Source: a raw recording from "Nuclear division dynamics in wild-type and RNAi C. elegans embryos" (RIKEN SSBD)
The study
A collection of 3D time-lapse recordings of early C. elegans embryos, either wild type (N2) or with one gene silenced by RNAi, made to measure nuclear division dynamics.

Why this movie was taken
It is one recording of many, not chosen for what it shows, and may be uneventful. The embryo is treated with RNAi against R08D7.2; the record does not say what this gene does or how well it was silenced. Imaging is label-free DIC, so grey levels reflect optical relief, not a marker. The six panels are six focal planes of the same embryo, 3.5 µm apart, in reading order; a nucleus can pass from one panel to the next, so the same object should not be counted twice. Scale 0.158 µm per pixel. There are 180 frames, 40 s apart, from 0 to 119.3 min; time since fertilisation is not recorded and anterior is not marked. Each frame was shrunk and divided by its median brightness, so overall brightness changes are not meaningful. 23 frames are missing and appear black. No wild-type embryo is shown alongside.

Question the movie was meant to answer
When and where do nuclei divide in an early embryo after RNAi of R08D7.2?

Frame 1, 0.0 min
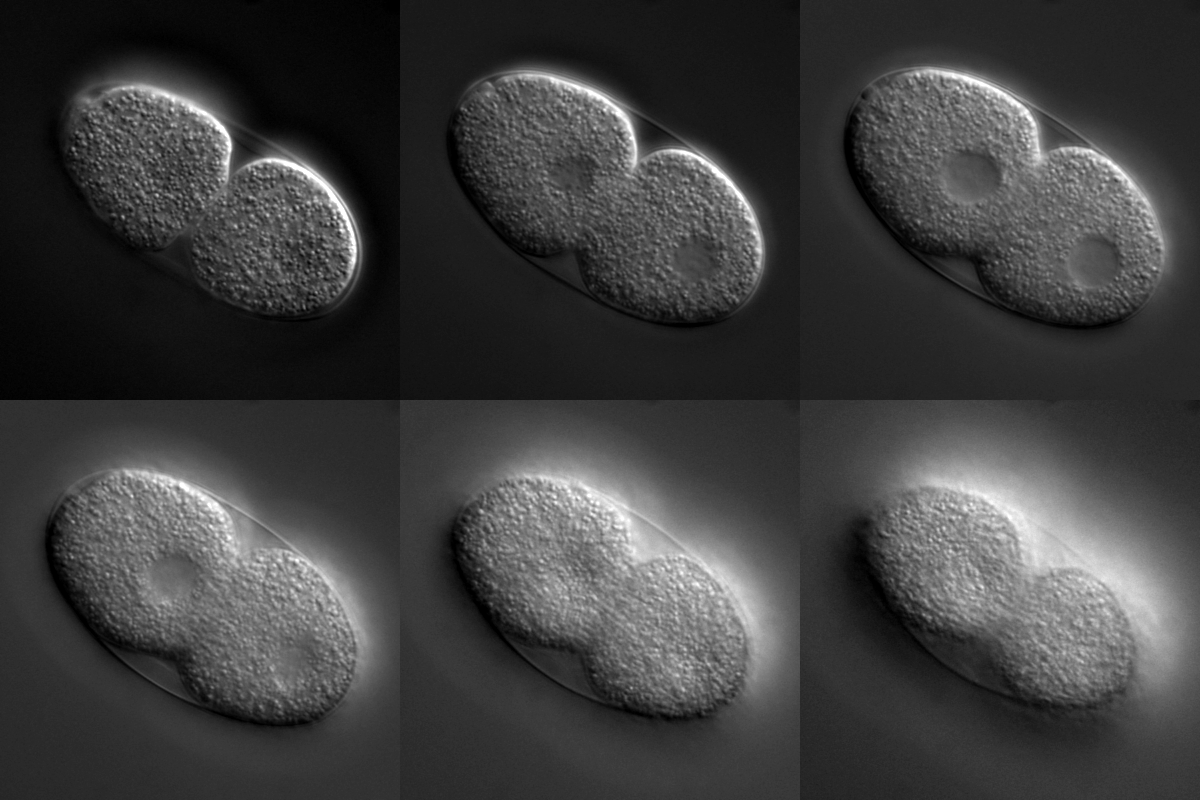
The system is an early *C. elegans* embryo, in which a one-cell zygote normally polarises, brings the oocyte and sperm pronuclei together, and divides unequally into a larger anterior AB and a smaller posterior P1. Its descendants then divide on lineage-specific schedules, AB before P1. Nuclei exclude yolk granules and so appear as smooth areas in DIC; when an envelope breaks down, that area disappears. The recording probes whether R08D7.2 RNAi alters the timing or placement of these divisions, but with no wild-type alongside, mild delays will be hard to judge.

The embryo, about 56 µm long, now holds two intact, rounded nuclei, roughly 7–8 µm across, both sharpest in the third plane, so neither is in mitosis. A deep constriction encircles its middle, yet granular cytoplasm seems continuous through the neck and I see no clear membrane across it. This is most likely a zygote in pseudocleavage, when actomyosin contractility transiently pinches the cell during polarisation. The nucleus nearer the middle would then be the migrating oocyte pronucleus, and the one nearer the lower-right end the sperm pronucleus, making that end posterior. A two-cell embryo remains possible: pronuclei would meet as the furrow relaxes, whereas AB and P1 nuclei would stay apart and divide separately.

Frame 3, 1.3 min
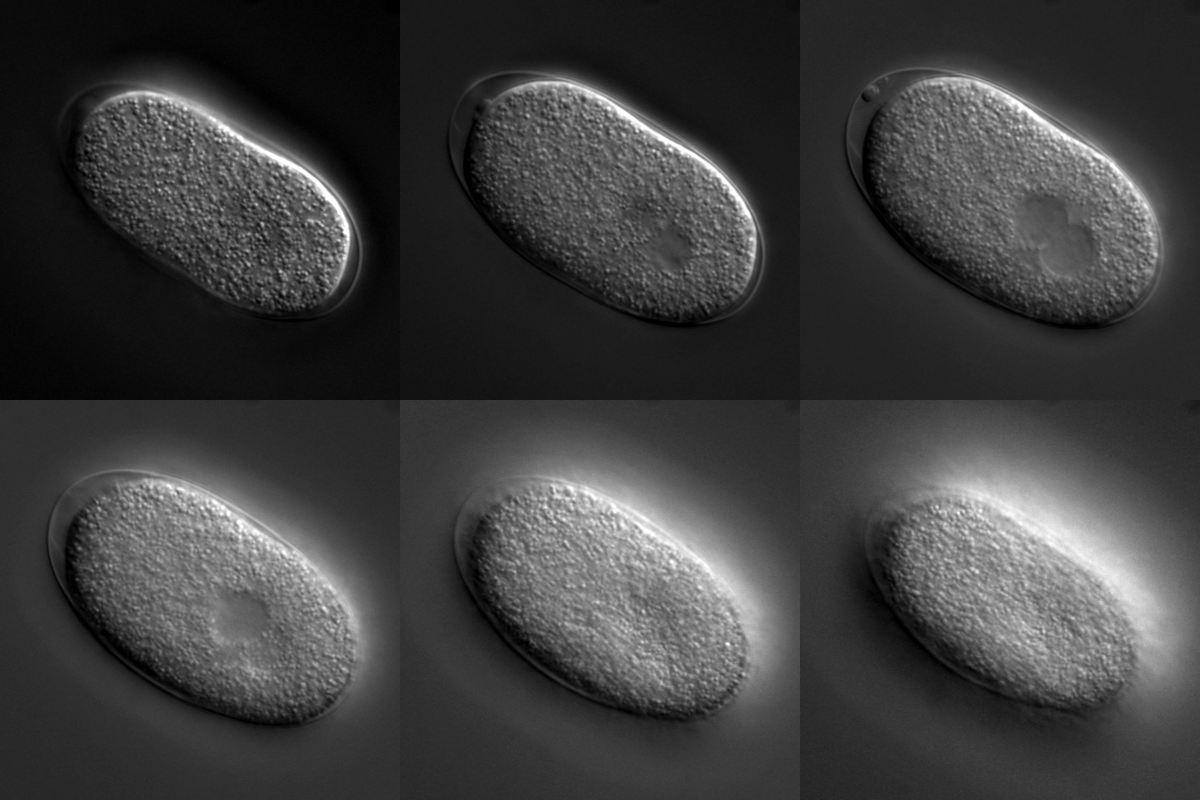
The zygote has brought its two pronuclei together while its cortex relaxed, which settles the earlier question: this is a one-cell embryo ending pseudocleavage, not AB and P1. The oocyte pronucleus travelled about 9 µm in the first 40 s, while the sperm pronucleus shifted only a few micrometres inward; by 1.3 min they are pressed together in the half of the cell nearer the lower-right end. In wild type, this fast final approach is driven by dynein pulling the oocyte pronucleus along microtubules of the sperm asters, so that machinery probably still works here.

Over the same interval the furrow became shallow, then nearly vanished, as expected when actomyosin contractility subsides. The cell has also drawn back from the shell at the opposite end, where a small body, probably a polar body, lies in the gap. This supports that end being anterior. Both pronuclei remain smooth and distinct, so envelope breakdown is not evident; the joined pair should next centre and rotate.

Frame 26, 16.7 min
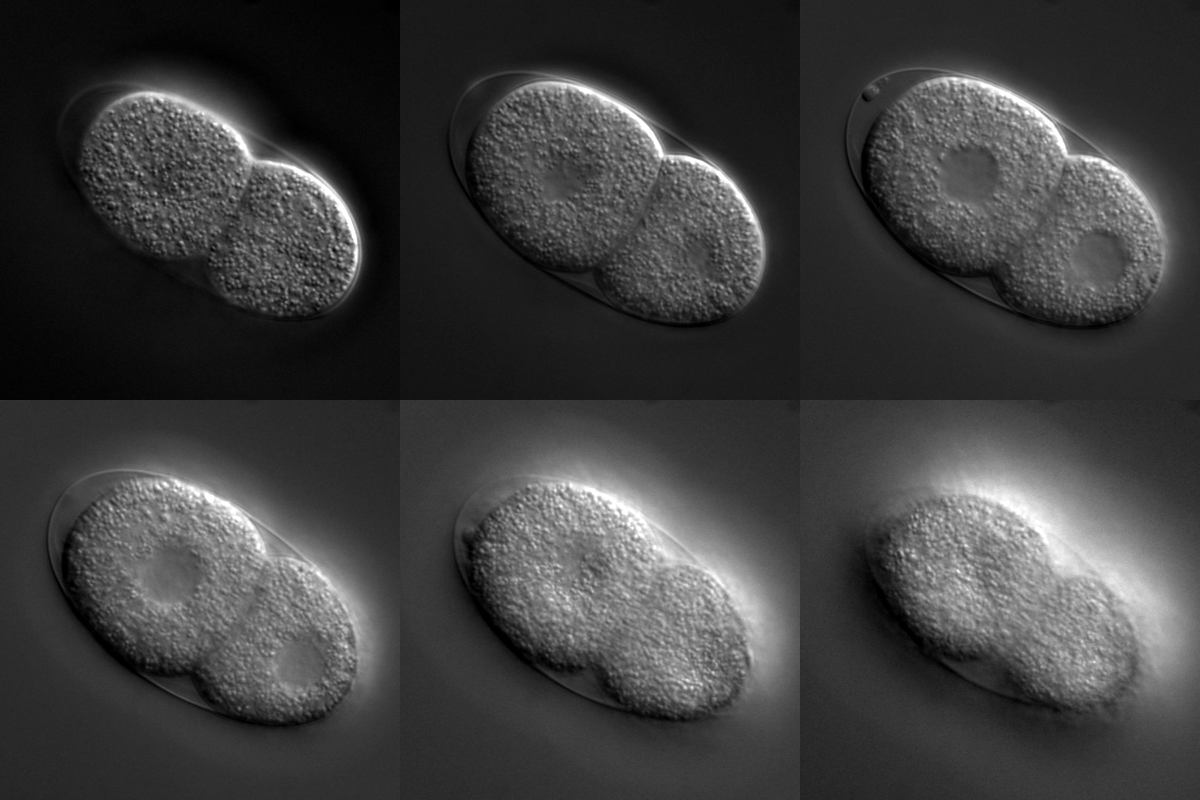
The zygote has completed its first mitosis and unequal cytokinesis, and both daughters are now in interphase. The joined pronuclei moved to the cell centre by 4.0 min. Their smooth outline then gave way to an elongated, granule-poor spindle along the long axis by 6.7 min, so envelope breakdown fell between these times. A partition crossed the cell by 9.3 min, and rounded nuclei filled out in both daughters by 14.0 min.

AB now spans about 28 µm of the long axis and P1 about 23 µm. This agrees with the inferred polarity: in wild type, PAR proteins bias cortical dynein pulling so that the spindle shifts posteriorly, and the furrow follows its midzone. Spindle alignment, displacement and cytokinesis therefore show no obvious defect here.

By 16.7 min the AB nucleus has moved a few micrometres deeper, toward AB's middle, probably as its centrosomes centre it. Neither nucleus has visibly entered mitosis, so the AB-P1 delay is not yet measurable.

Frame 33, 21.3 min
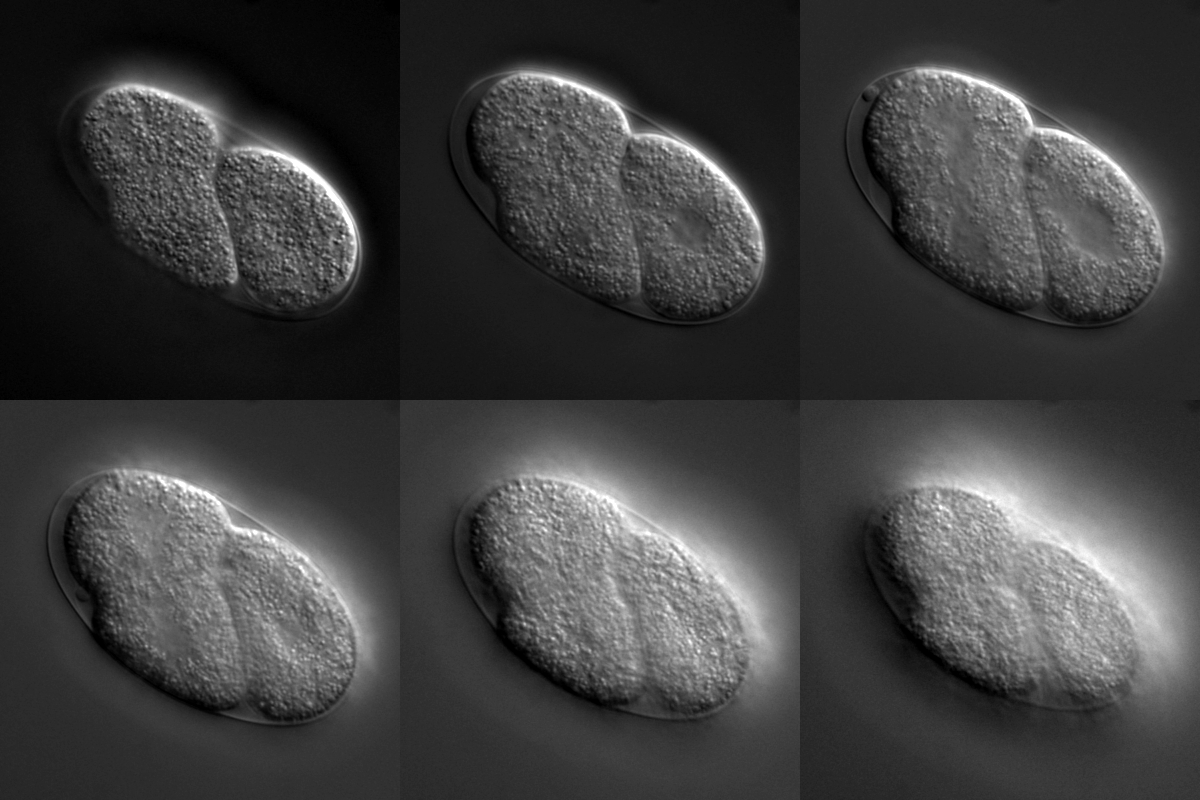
AB has entered mitosis ahead of P1 and is now in anaphase or later, with cytokinesis beginning. AB's nucleus, still clear at 18.0 min, fades at 18.7 and has lost its outline by 20.0, bracketing envelope breakdown. By 21.3 min AB has stretched to about 41 µm, obliquely across the embryo, with granule-poor areas toward its two ends, probably spindle asters, and a furrow indenting its anterior flank. Cytokinesis is not complete.

The stretching AB is confined by the shell, so its lower end slides posteriorly and tilts the AB-P1 boundary, pushing P1 to the opposite side. In wild type this skew places ABp behind ABa and sets the dorsal side; the lower end is probably the future ABp.

P1's nucleus stays distinct through 20.7 min. At 21.3 min its clear zone is elongated along the long axis, suggesting late prophase or envelope breakdown. The lag of roughly 2 min resembles wild type, where AB's higher PLK-1 and CDC-25 and P1's checkpoint activity contribute.

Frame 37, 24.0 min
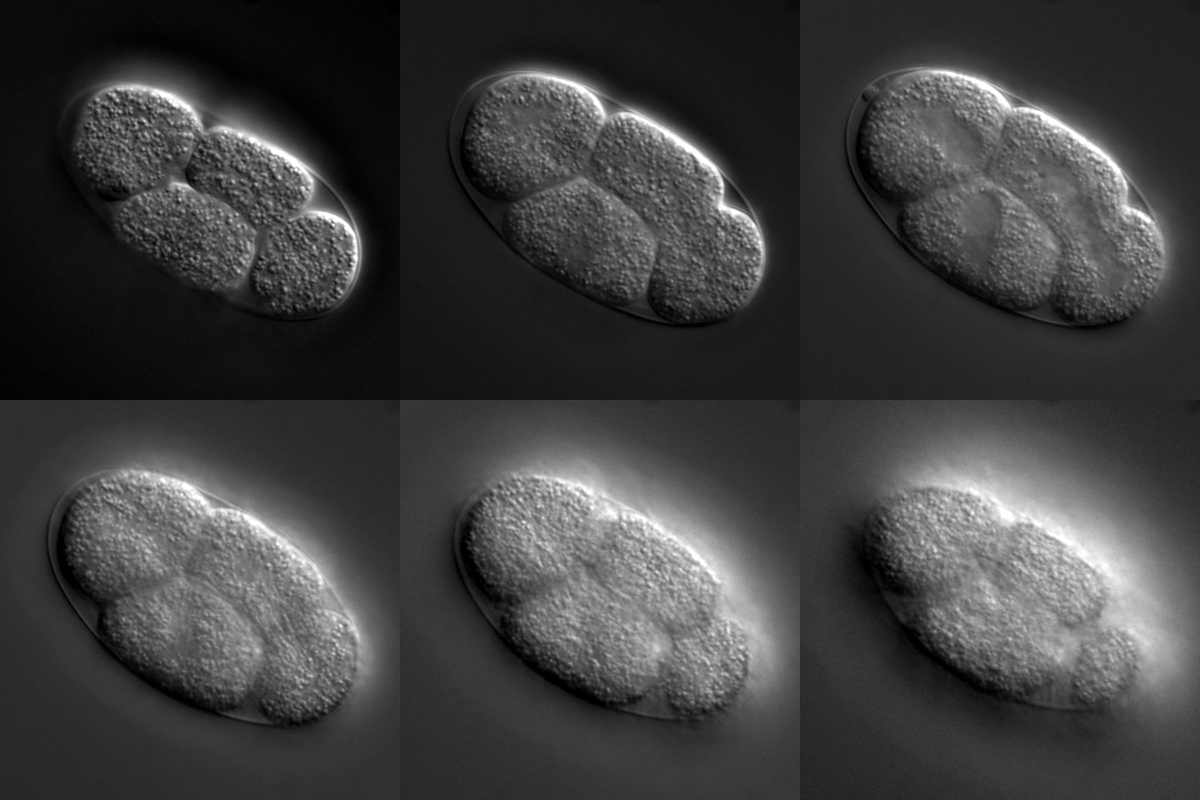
The embryo is reaching the four-cell stage, with AB already split and P1 now in cytokinesis. AB's furrow cut deeply inward by 22.0 min, and by 23.3 min a boundary separates ABa from ABp in the central planes. Smooth areas in both by 24.0 min are probably re-forming nuclei.

P1's clear zone narrowed and lengthened along the long axis from 22.0 to 23.3 min, consistent with spindle assembly and anaphase. By 24.0 min its furrow has separated the daughters in the outer planes, while cytoplasm still runs through a neck in the third. P1's furrow trails AB's by 2-3 min, preserving the order. In this view P1's spindle lay about 20° from the long axis. AB's was nearly transverse at first but had tilted to about 50° by late anaphase, so the two ended only some 30° apart. In wild type, cortical dynein rotates P1's spindle onto the long axis, and the shell tilts the elongating AB.

The daughters form a rhombus: ABa anterior, P2 posterior, ABp on the future dorsal side and the larger EMS opposite, supporting the earlier ABp identification. This layout lets P2 contact both ABp and EMS, which elsewhere receive its Notch and Wnt signals respectively.

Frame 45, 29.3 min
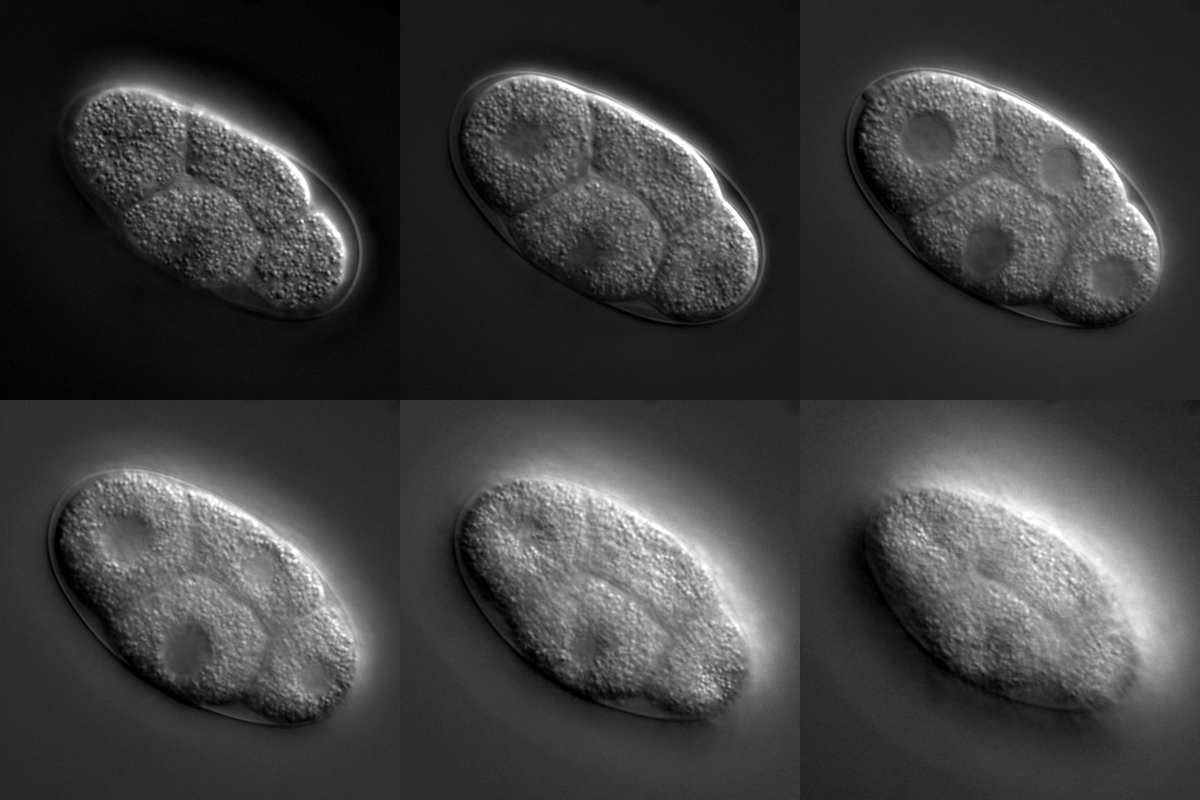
The embryo is now at the four-cell stage, with all four blastomeres in interphase. P1's cytokinetic neck has closed by 26.0 min, separating EMS from P2. Smooth, rounded nuclei have filled out in ABa, ABp and P2 by 26.7 min, but EMS's nucleus becomes distinct only by about 28.7 min, perhaps partly because of its depth. As envelopes re-form around decondensing chromatin, nuclear import swells them and keeps yolk granules out. By 29.3 min ABa's nucleus spans roughly 8 µm and EMS's about 7 µm, consistent with the AB daughters leaving mitosis first, though cell size and focal plane also matter.

The cells also change shape. P2 is nearly spherical around 26–27 min, then flattens against EMS and ABp and draws away from the posterior shell in the upper planes. Clefts between other neighbours become shallower too. Falling cortical tension after cytokinesis, together with cadherin adhesion, probably broadens these contacts. No nucleus has visibly broken down, so the next division order remains open.

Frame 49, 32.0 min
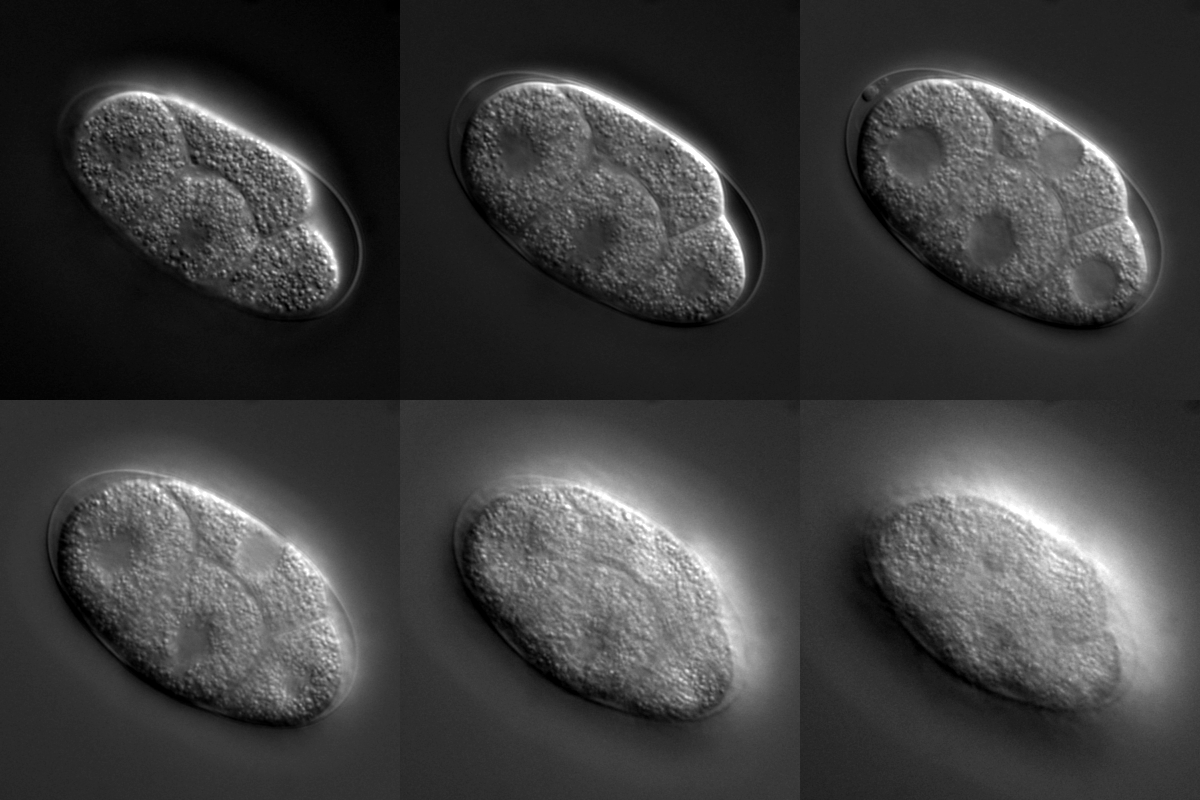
The embryo remains at the four-cell stage while its blastomeres compact, probably because E-cadherin (HMR-1) contacts spread and actomyosin tension pulls the outer surface smooth. The cleft between ABp and P2 closes by 30.7 min, and the cell mass draws in from both ends of the shell, exposing the polar body beside ABa. ABa and ABp bulge into EMS along curved borders, whereas the EMS-P2 groove persists. The ABa-ABp border becomes hard to trace, more likely through a tilted or tightened contact than fusion, since their nuclei stay well apart.

All four nuclei still exclude granules, so none has visibly broken down. ABa's has grown to about 9 µm, consistent with continued nuclear import. EMS's nucleus shifts toward its outer surface and becomes clearer in the fourth plane, while P2's appears in the second by 32.0 min; a slight roll of the embryo could contribute alongside movement within the cells. AB's daughters are about 11 min past AB's anaphase, too early to suggest a delay.

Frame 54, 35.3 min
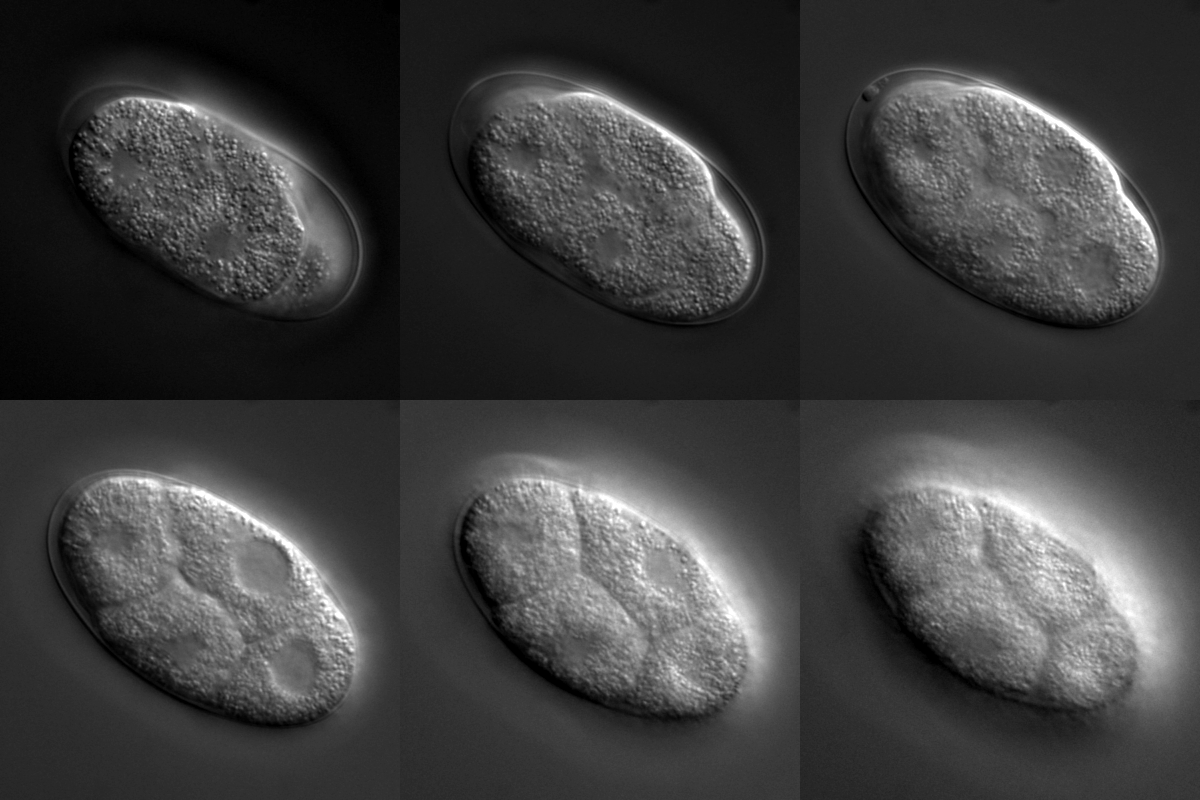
ABa and ABp have entered mitosis nearly together, while EMS and P2 still keep intact nuclei. The smooth nuclei of both AB daughters, distinct at 32.7 min, shrink and lose their outlines by about 34.0 min, bracketing envelope breakdown roughly 14 min after AB's own. With no wild-type alongside, that interval shows no obvious delay.

By 35.3 min, small clear areas lie in the upper and deeper planes of each AB daughter. These are probably spindle asters, with spindles largely along the imaging axis and anaphase likely under way. I cannot confirm cytokinesis. In wild type these spindles start near left-right and then skew, helping set left-right asymmetry; this end-on view does not establish a skew here.

From 34.0 min, the AB daughters take over the uppermost plane as the EMS and P2 nuclei move deeper, both clear in the fourth plane. AB elongation inside the shell probably displaces them, though embryo roll could contribute. The ABa-ABp border is again distinct, arguing against fusion.

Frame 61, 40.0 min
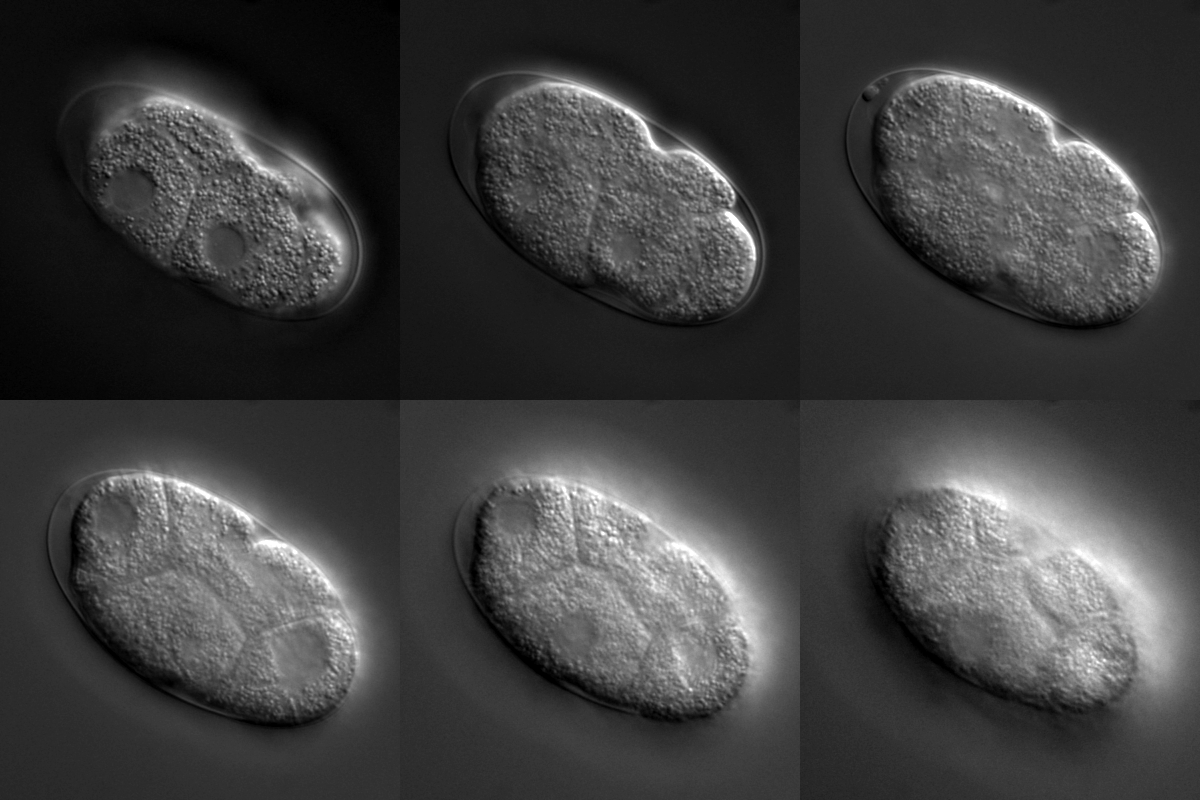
The AB lineage has completed its third division, giving four granddaughters, while EMS has entered and nearly finished its own mitosis. ABa's and ABp's shallow daughters each have a re-forming nucleus by 37.3 min. By 40.0 min those two are sharply rounded and two deeper sister nuclei are visible, supporting the earlier inference of depth-directed spindles.

The deeper nuclei lie several micrometres anterior to their shallow sisters, so the divisions were skewed. In wild type the left daughters sit more anteriorly; this matches if the first plane is nearest the viewer and the image is not mirrored.

EMS's nucleus is still discernible at 37.3 min but gone by 38.7, about 4 min after ABa and ABp broke down. A shallow notch at 39.3 min deepens by 40.0, splitting EMS across the long axis into a probable anterior MS and posterior E. In wild type, P2's Wnt and Src signals align this spindle. Cytokinesis looks incomplete, and P2's nucleus remains intact, preserving the expected order.

